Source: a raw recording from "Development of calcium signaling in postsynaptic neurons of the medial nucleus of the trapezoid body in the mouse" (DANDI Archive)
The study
The MNTB is an auditory brainstem relay of glycinergic neurons, each driven by a giant glutamatergic synapse, the calyx of Held. The authors image calcium in brainstem slices from mice aged one day to three weeks (hearing starts at about day 12) while giving transmitter receptor agonists or trains of electrical stimuli, to ask how receptor-mediated calcium signalling changes with age.

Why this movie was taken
It is one of many recordings across ages and agonists, not chosen for what it shows. Here NMDA, agonist of NMDA-type glutamate receptors, is applied to a slice from a female mouse at postnatal day 21. Drug times and dose are not stored; acquisition names in the metadata ("NMDA-Ctr_1", "NMDA-2") do not settle which application this is. Widefield GCaMP fluorescence (brighter when calcium rises). Left: fluorescence, fixed contrast, not bleach-corrected. Right: dF/F against the first 40 s, roughly bleach-corrected using fading up to the last 40 s; dark grey is no change, black -5.6%, white +16.7%. No motion correction: paired light and dark edges suggest movement, slowly darkening cells may be bleaching, and bands or uniform shifts may be optical. 0 to 594.8 s, 100 frames about 6 s apart (every second raw frame), pixels binned 4x4; scale not recorded.

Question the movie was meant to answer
Does calcium change in MNTB cells during the NMDA recording at this age and, if so, when, in which cells and for how long?

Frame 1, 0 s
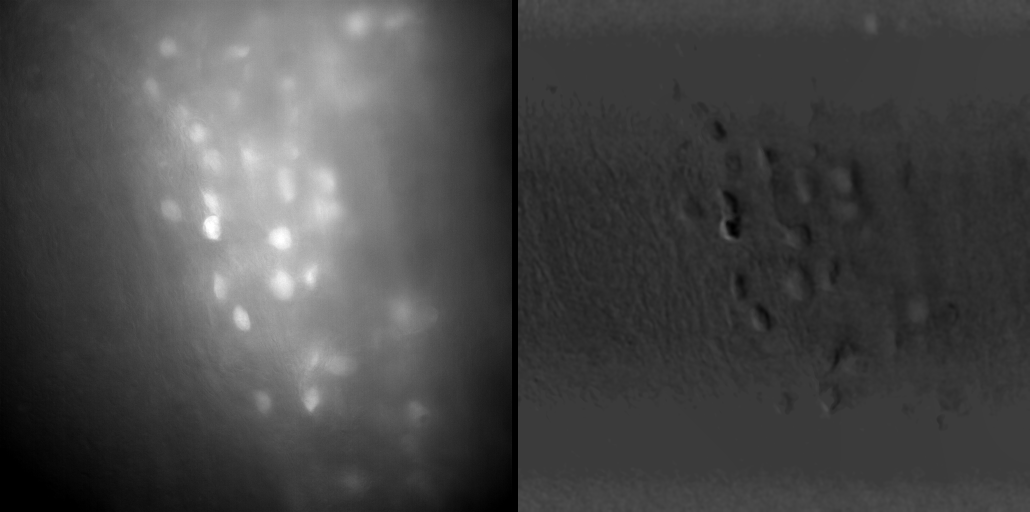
The principal neurons of the MNTB sit in this slice as about two dozen GCaMP-bright, round to oval cell bodies, scattered within a diffuse glow that probably comes from out-of-focus neurons and neuropil. In the intact brainstem, each is driven by one calyx of Held, whose glutamate opens fast AMPA receptors and slower, calcium-permeable NMDA receptors; the neuron then sends precisely timed glycinergic inhibition to other auditory nuclei.

Bath NMDA would bypass the calyx and test the neurons' own receptors. Calcium could enter through NMDA receptors directly, or through voltage-gated channels if the cell depolarizes, while pumps, exchangers and buffers oppose the rise. Magnesium block limits NMDA current near rest, and in other studies these currents shrink around hearing onset, so at day 21, nine days past it, a response may be small or confined to some cells.

For now the neurons appear to be at baseline. Their somata differ in brightness, which may reflect GCaMP expression, depth or resting calcium, and a few very bright ones could be stressed. No cell shows a clear whole-soma calcium rise: dF/F is near zero, and the paired light and dark rims suggest slight tissue movement, so a real response should fill a soma and persist.

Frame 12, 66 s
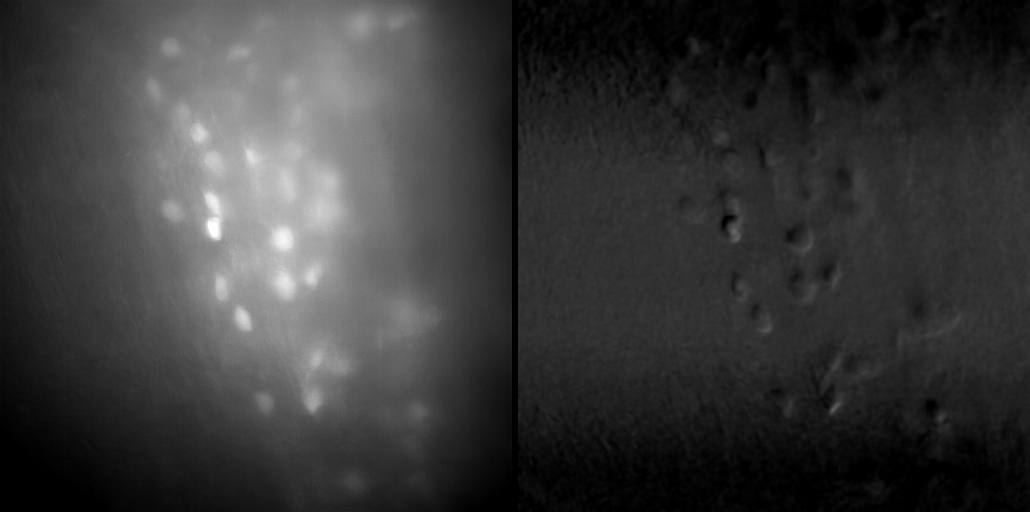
The MNTB neurons show no calcium response over this first minute, although some somata do brighten as a whole. During the first 36 s several cells in the long chain stand out more from their surroundings, one of them by about a third, and stay that way, while blurred, deeper-looking cells on the far side fade. Calcium entering through NMDA receptors or voltage-gated channels should not raise one depth and lower another, so the slice is probably settling through the focal plane. Because this happens during the baseline, dF/F largely hides it.

The tissue also drifts sideways. From about 36 s, somata across the nucleus develop a dark rim on one side and a bright rim on the other, all facing roughly the same way. Perfusion flow could cause this; agonist-induced swelling is possible but untested here.

From about 42 s the whole field dims by a few per cent, cell-poor tissue included, and the bands at both ends rise and fall between frames, so neither identifies somatic calcium being cleared. Either NMDA has not yet reached the cells, or any response is too small to separate from these changes.

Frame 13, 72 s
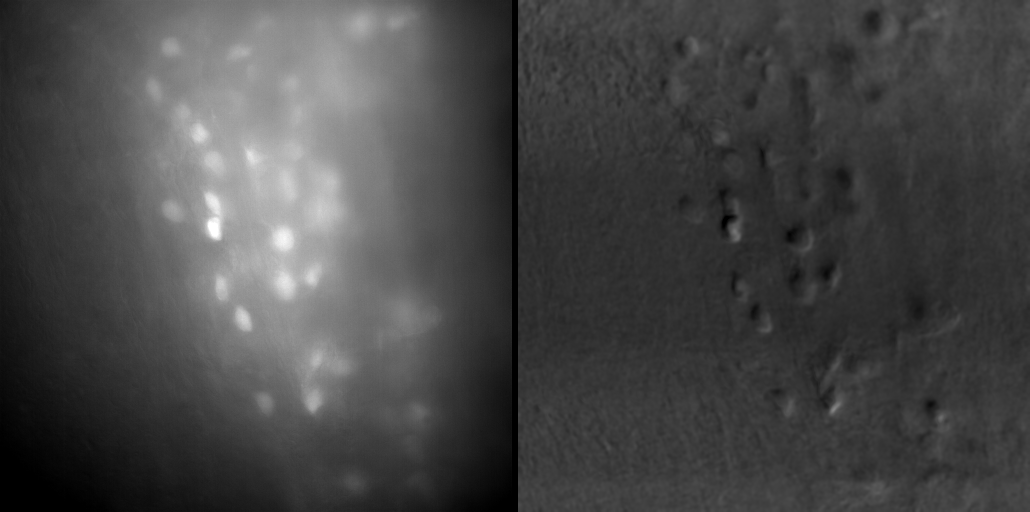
The MNTB neurons still show no calcium response that can be separated from movement. The same somata keep the dark rim on one side and the bright rim on the opposite side, almost unchanged since 66 s, so the tissue has moved little further in these six seconds.

The broad brightening at the two ends of the field crosses cells and cell-free tissue alike, as the optical bands did earlier, so it is not neuropil calcium rising. Its lifting uncovers somata at one end of the nucleus, one of them dark in the middle with a paler surround. That pattern suits a cell slipping slightly out of focus better than one clearing calcium, so the drift probably has a depth component too.

A modest NMDA receptor response could still be hidden under these shifts, but any large, nucleus-wide calcium entry has not begun.

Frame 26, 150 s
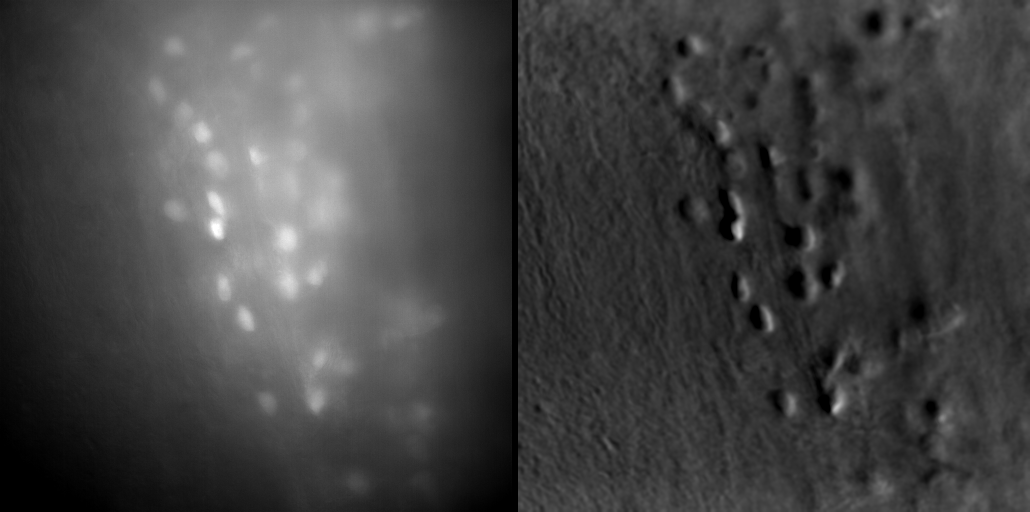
The MNTB neurons still show no calcium rise that stands apart from movement. Between 72 and 150 s no soma brightens throughout and stays bright; most somata, especially the brightest, fade slightly, as expected from bleaching or a small focus change.

What progresses is the tissue drift. It changes little up to about 96 s, then grows steadily, and its direction turns: the dark rims, once diagonal, now lie squarely on one side of each soma with the bright rims opposite. Somata across the nucleus shift by a similar small amount, and fine parallel streaks, probably fibre bundles, emerge even in cell-poor tissue. The slice is therefore sliding largely as one piece, which weakens the earlier idea of agonist-induced swelling, since swelling should push cells apart.

If NMDA is already present, magnesium block and developmentally reduced NMDA receptors could keep calcium entry small. Equally, the drug may not have arrived, so this silence does not yet show unresponsiveness.

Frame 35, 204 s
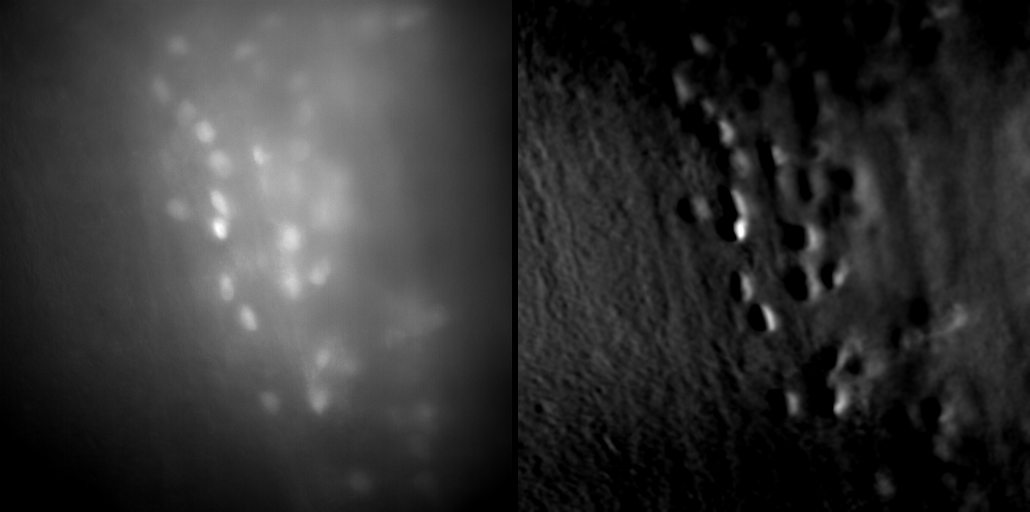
One principal neuron, in the chain of somata just above the brightest pair, takes up calcium in a brief, clear burst. Between 180 and 186 s its whole soma brightens by about 8%, making it roughly 60% more prominent above its surroundings, while its neighbours keep their paired edges. The signal then falls steadily: more than half of the extra brightness is gone by 198 s and about three quarters by 204 s. A rise within one six-second step and a decay over some twenty seconds fits a burst of calcium entry followed by pumping and buffering, slowed by the sensor. No movement of the cell accompanies it.

What triggered it is not shown: NMDA, spontaneous firing or input from its calyx could all do so. A bath agonist reaching the nucleus should usually engage many cells for longer.

The other neurons show no separable calcium rise. Their rims strengthen in the same direction as the slice keeps sliding. The darkening at both ends of the field at 156 and 204 s spans cells and background alike and reverses in between, so it does not report falling calcium.

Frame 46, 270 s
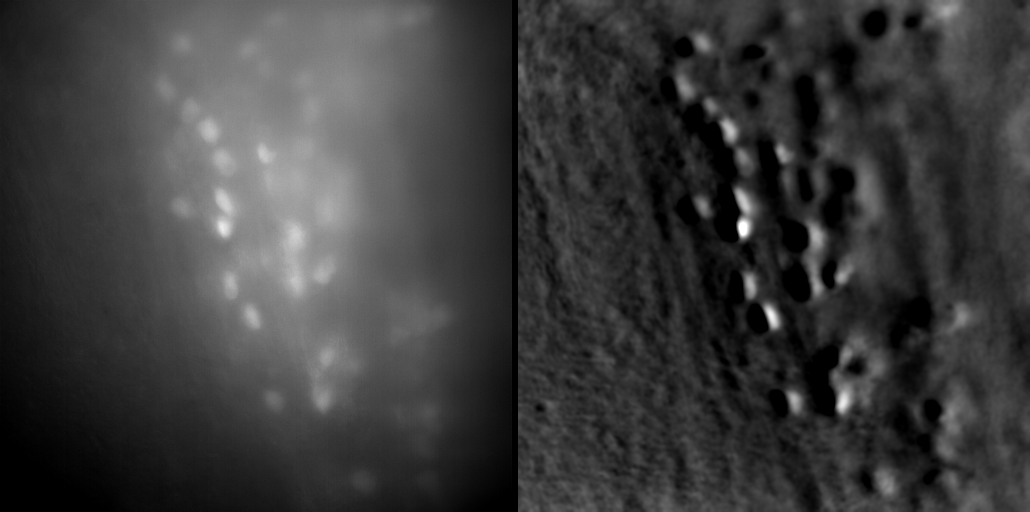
A second principal neuron takes up calcium briefly, this one in the middle of the nucleus beside the two large bright central somata. Its bright, displaced body strengthens at 246 s, peaks at 252 s about 3% above its earlier level, and is back by 264 s, while the somata around it do not change. A rise and fall over about twenty seconds in one cell fits a short burst of calcium entry. It comes a minute after the 186 s event, and that first neuron does not flare again, so the cells are acting one at a time rather than being driven together.

The other MNTB neurons show no separable rise. The slice slides faster here than at any time so far, about a quarter of a soma width, and somata across the nucleus move together. Several blurred, probably deeper cells remain dark with little bright partner; bleaching or loss of focus explains this better than falling calcium. The darkening at both ends at 240 s crosses cells and background and is gone by 246 s, too abrupt and widespread for calcium clearance.

Large, shared calcium entry has therefore not appeared by four and a half minutes. With the drug time unknown, late delivery and a weak mature NMDA response both remain possible.

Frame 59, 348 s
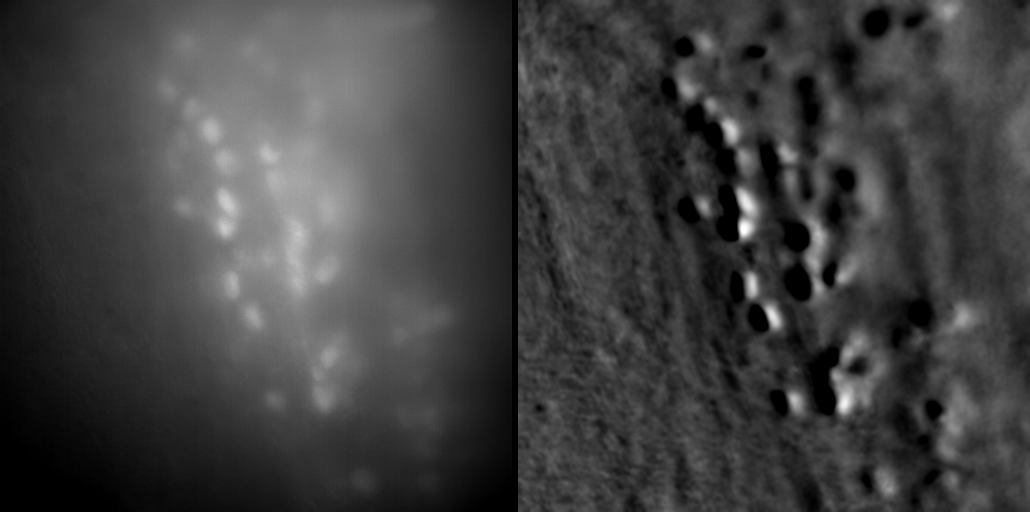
The MNTB neurons show no calcium rise that can be separated from tissue movement between 270 and 348 s. The sideways slide has slowed to about a third of its previous rate, so a broad, sustained NMDA response should be easier to see, yet no group of somata fills with brightness and no single cell flares.

The remaining change is one of focus. The brightest pair parts ways: its lower cell loses about a third of its prominence and its outline softens, while the upper cell dims only slightly. The two large central somata smear into a blurred band. The small group at the tapered end lightens in dF/F around its dark-centred spot, but its two main somata broaden; one dims and the other only holds its level. That fits blurred, displaced cells spreading light over formerly darker tissue better than slow calcium entry, although a small rise in a cell cannot be excluded.

Between about 290 and 325 s the whole field brightens by one or two per cent, cell-poor tissue included, and then fades again. With no soma standing out, this is probably optical. So is the darkening at both ends at 336 s, which crosses cells and background and has lifted by 348 s.

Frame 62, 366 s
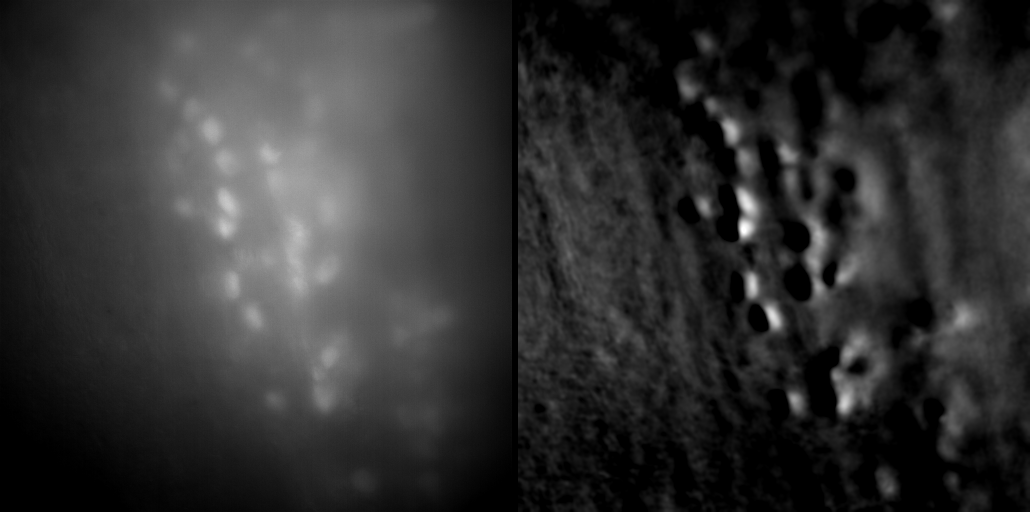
The MNTB neurons show no new calcium signal between 348 and 366 s. Their paired rims keep the same direction and width through 360 s, so the slice has almost stopped sliding. With the tissue this still, even a modest calcium rise filling a soma should stand out in the middle of the nucleus, and none does.

The small group at the tapered end, where slow calcium entry was a possibility, holds its patchy pattern around the dark-centred spot without brightening further. This does not settle the cause, but it gives no support to a building NMDA response.

At 366 s both ends of the field darken within one six-second step, across somata, fibre-rich tissue and background alike. As in earlier episodes, this is probably optical rather than calcium clearance, though it could mask small rises in the outermost cells at this moment.

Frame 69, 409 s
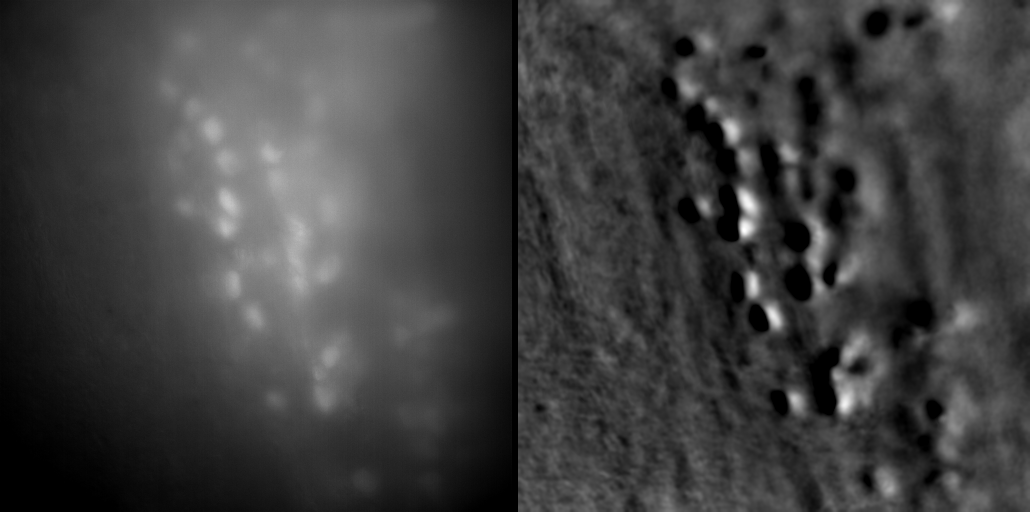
The MNTB neurons hold steady from 366 to 409 s, with no soma filling with GCaMP signal or showing a brief flare. The slice is not quite still: somata drift on together by about a twentieth of a soma width, too little to see from one step to the next. The patchy group at the tapered end follows this drift and its somata do not gain signal, so a slow calcium build-up there looks less likely than a focus or tilt change.

The darkening at both ends lifts by 373 s, in one step, across cells and background together, which supports its optical origin. The outermost somata it had obscured reappear with dark patches or paired rims, without a whole-soma rise.

This steadiness argues against large, fresh calcium entry during these 43 s. It does not exclude weak NMDA receptor current that magnesium block, buffering and extrusion keep small, particularly since out-of-focus glow dilutes each soma's dF/F. Whether NMDA is present now remains unknown.

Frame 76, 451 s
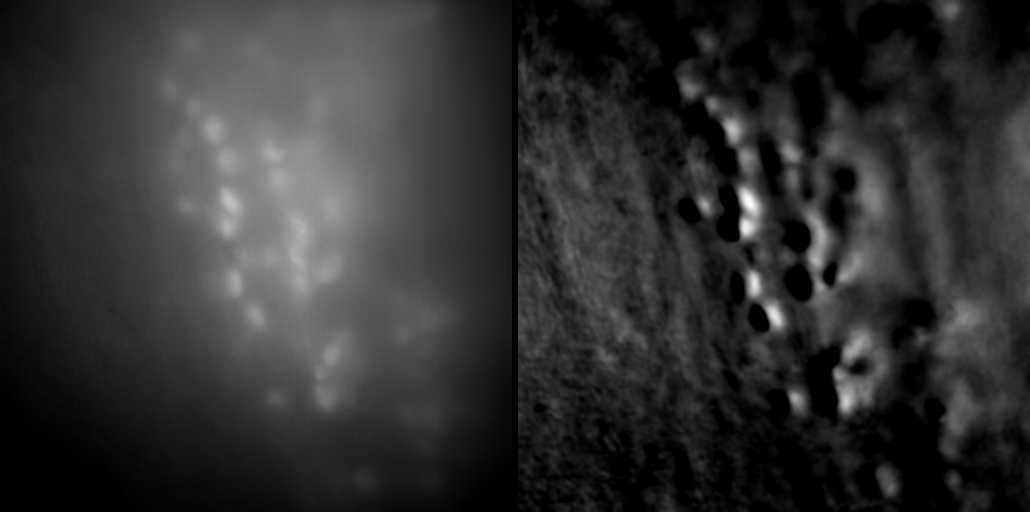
The MNTB neurons show no new calcium signal between 409 and 451 s. The slice slides a little faster again, by nearly a tenth of a soma width, but all somata move together and none brightens beyond its neighbours. Followed with the tissue, the central cells and the group at the tapered end only fade slowly, giving no sign of calcium building up there.

The darkening at both ends comes on by 433 s, deepens at 439 s, lifts at 445 s and returns at 451 s. It takes in somata, fibre-rich tissue and background together, so it is again probably optical, and it limits what can be said about the outermost cells in those frames.

Calcium entry and removal therefore seem balanced in the central neurons, within what this recording can resolve. That fits either absent NMDA or receptor current too weak to outpace buffering and extrusion. A brief transient between frames could also have been missed.

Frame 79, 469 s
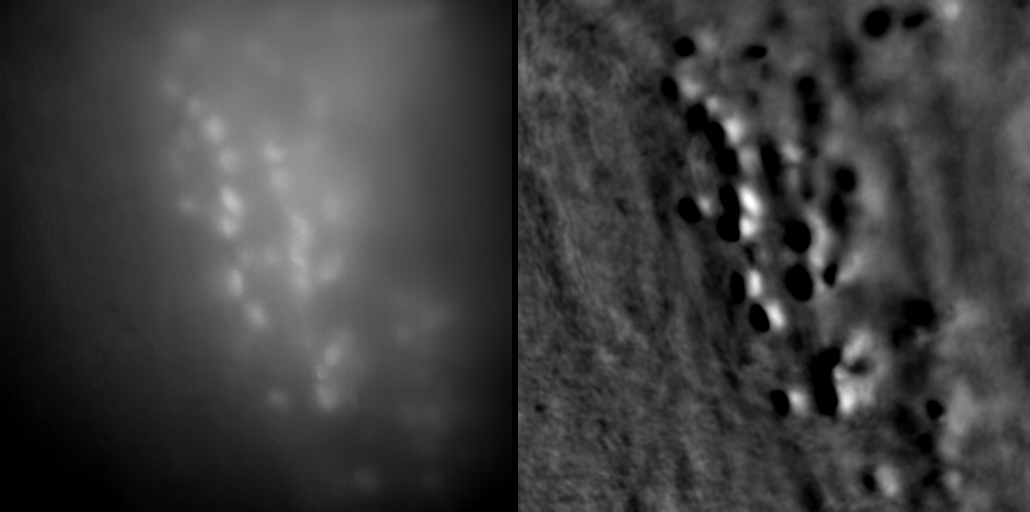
The MNTB neurons show no new calcium signal between 451 and 469 s. The slice is sliding almost as fast as during its earlier quickest stretch, about a twentieth of a soma width in 18 s, yet the somata travel together and none brightens beyond its neighbours, so calcium entry has not measurably outpaced removal. The patchy group at the tapered end moves with the rest and keeps its pattern.

The darkening at both ends eases at 457 s, partly returns at 463 s and lifts by 469 s. Somata, fibre-rich tissue and background recover together within one six-second step, which again points to optics rather than neuropil calcium. The outermost somata stand out once more as dark patches, some with a bright partner, much as after earlier lifts. They therefore show no sign of having built up calcium while obscured, although a brief transient or a rise smaller than their movement and fading could have gone unseen.

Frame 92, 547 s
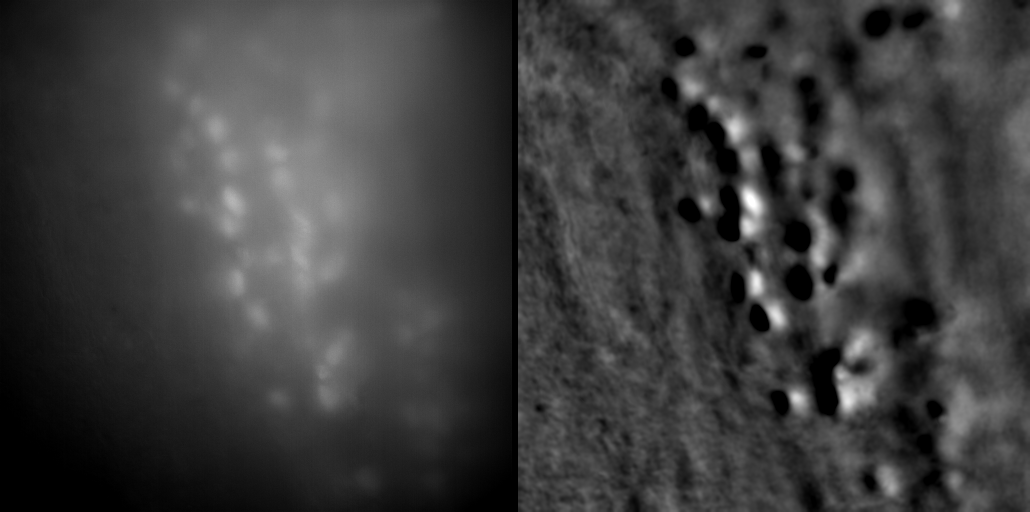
The MNTB neurons show no calcium response between 469 and 547 s. No soma flares or brightens clearly. The slide slows but does not stop, carrying all somata together by nearly another tenth of a soma width. One outer soma beside the group at the tapered end holds its level while its neighbours keep fading; that could be a slight calcium rise or a better focus, and is too small to choose. The outermost somata stay readable in most frames, so sustained calcium entry should be easier to recognise than during the faster slide.

One limit is that the correction for fading, set by the end of the recording, could flatten a slow rise shared by the whole nucleus. The uncorrected fluorescence argues against a large one, because most somata dim slightly, as bleaching or focus loss would produce. A small rise could still be offset by that fading. The cells are therefore either not exposed to NMDA or carry too little receptor current to outpace buffering and extrusion visibly; this stretch cannot separate the two.

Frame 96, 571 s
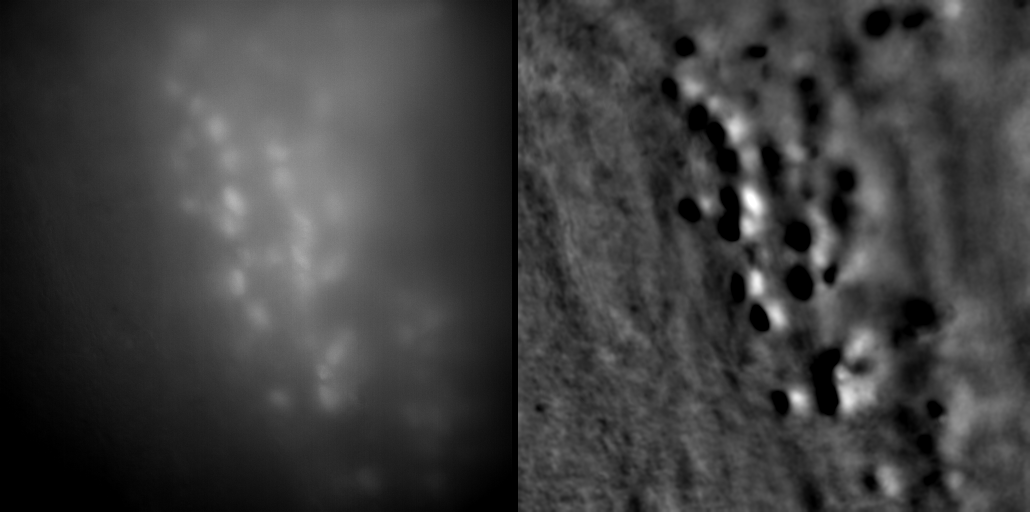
One outer neuron, lying beside the group at the tapered end, shows a small calcium rise, while the rest of the MNTB neurons show none. Its bright side strengthens from 553 s, peaks at 565 s a little over 1% above its earlier level and has mostly fallen back by 571 s. The somata next to it fade steadily throughout, and no other soma in the field changes as much, so movement or a change of illumination is an unlikely cause. The event is small, and one cell acting alone suggests its own firing or synaptic input rather than a drug reaching the whole nucleus, though NMDA is not excluded.

The slice has by now slid about one soma width from its start, so each dark side marks where a soma was and each bright side where it lies. New calcium entry should therefore mainly strengthen bright sides. Apart from this cell they stay level or fade slightly, although the strongest are already at the limits of the dF/F display.

Calcium entry and extrusion thus appear balanced in nearly all cells this late. They may not be exposed to NMDA, or their mature, magnesium-blocked receptors may pass too little calcium to detect.

